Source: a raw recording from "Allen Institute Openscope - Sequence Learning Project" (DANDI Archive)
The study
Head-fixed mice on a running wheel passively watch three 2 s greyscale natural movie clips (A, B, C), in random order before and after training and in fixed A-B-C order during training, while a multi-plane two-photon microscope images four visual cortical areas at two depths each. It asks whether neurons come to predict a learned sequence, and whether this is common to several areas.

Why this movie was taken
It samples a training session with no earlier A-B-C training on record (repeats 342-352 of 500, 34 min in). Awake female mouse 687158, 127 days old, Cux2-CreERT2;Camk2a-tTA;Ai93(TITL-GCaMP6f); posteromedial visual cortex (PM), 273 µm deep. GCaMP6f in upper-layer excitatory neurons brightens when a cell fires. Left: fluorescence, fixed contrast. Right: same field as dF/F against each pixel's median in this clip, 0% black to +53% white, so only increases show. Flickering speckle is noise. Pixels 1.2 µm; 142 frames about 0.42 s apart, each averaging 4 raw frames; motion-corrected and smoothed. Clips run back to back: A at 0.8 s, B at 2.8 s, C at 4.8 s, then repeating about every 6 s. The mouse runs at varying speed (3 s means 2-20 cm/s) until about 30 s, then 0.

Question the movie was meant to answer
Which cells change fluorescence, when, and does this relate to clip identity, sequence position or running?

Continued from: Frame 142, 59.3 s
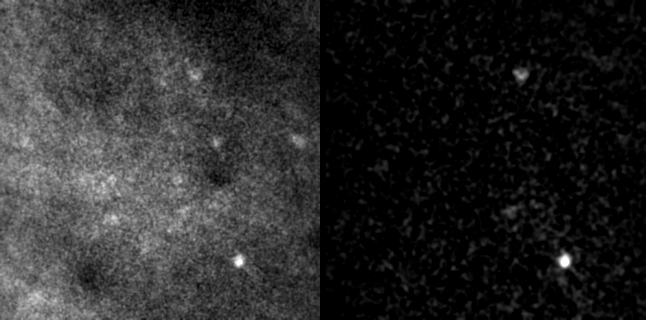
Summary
In this PM field, upper-layer excitatory neurons fire sparsely: spikes admit calcium, GCaMP6f brightens, and the signal fades after firing slows. Mostly a handful of cells were active at once, in brief bursts, and the set turned over within about a second. Active sites fell from about six per frame in the first 15 s to three from 15 to 30 s, and to fewer than two after the mouse stopped at about 30 s. Under this turnover, part of the pattern repeated every 6 s, with the A-B-C cycle.

One neuron beside the dark gap, probably a vessel, behaved differently. It jumped at 8.0 s, showed probable dendrites at 8.4 s, stayed above the display limit for about seven seconds across all three clips while slowly declining from 10.5 s, and reached its median by 21.0 s. It burst again from 29.4 s and declined by 37.4 s. Both bursts began as the mouse slowed.

At rest firing nearly ceased at 41-44 s, then resumed in late A at 44.2 s and strongly in B at 45.4 s and 51.3 s.

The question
Clip identity and sequence position: activity at the same point of successive cycles is weakly but clearly alike (mean correlation of one cycle with the others 0.06, against at most 0.02 in 95% of shuffles), both before and after the stop. About one active site in six repeats more than its own shuffles allow, against one in twenty expected. In another recording of this mouse with clips in random order, the same 6 s comparison finds no repetition. Examples: a lower far-side cell fired 1.2-1.5 s into A at 8.0, 14.3 and 26.1 s; a margin cell rose in four B clips in a row (33.2 to 50.9 s) but not the next; the cell below the gap fired early in C at 5.0 and 23.1 s. All missed some cycles. A-B-C order was fixed, so identity and position cannot be separated. A small cell at the A-to-B switch (2.9, 8.8, 26.9, 32.8 s) began before B at 2.5 and 32.4 s; late-A content explains this as well as anticipation does. The gap cell follows neither clip nor position.

Running: it is not required. Activity was higher before the stop, but the fall began by 15 s, while the mouse was still running, and speed explained little within the running period. In other work, running often lowers PM activity while making responses more reliable (PMC8967903). Some cells repeated only while running, others only at rest; one long stop and one near-stop (9-12 s) cannot settle this.

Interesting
1. The gap cell's two bursts outlast GCaMP6f clearance by many seconds, and both start as running wanes. Sustained input, a state change or intrinsic excitability could explain this. Epileptiform events occur in some Ai93 mice, rarely with Cux2-Cre, but they are brief and cover large regions of cortex (PMC5604087), unlike this single cell. I am confident of the long signal, not its cause. Unsaturated traces aligned to every stop in the session, and targeted electrophysiology, would test it.

2. Neighbours change partners. The three sources in the row of 5.0 s also fire apart: the middle one at 0.8 and 13.0 s, the uppermost at 24.0 s, the lowest at 28.2 s. This suggests separate neurons sharing input only sometimes, with fairly high confidence. Session-long correlations and a structural z-stack would show whether their coactivity exceeds chance.

3. Different cells seem to follow the sequence in different states: the A-locked cells of the running period fall silent at rest, when a B-locked margin cell appears. State-dependent gain could do this; slow drift over the minute is a serious alternative, and my confidence is low. Many alternations of running and rest, with pupil recordings and an activity-independent red marker for focus, would separate these.

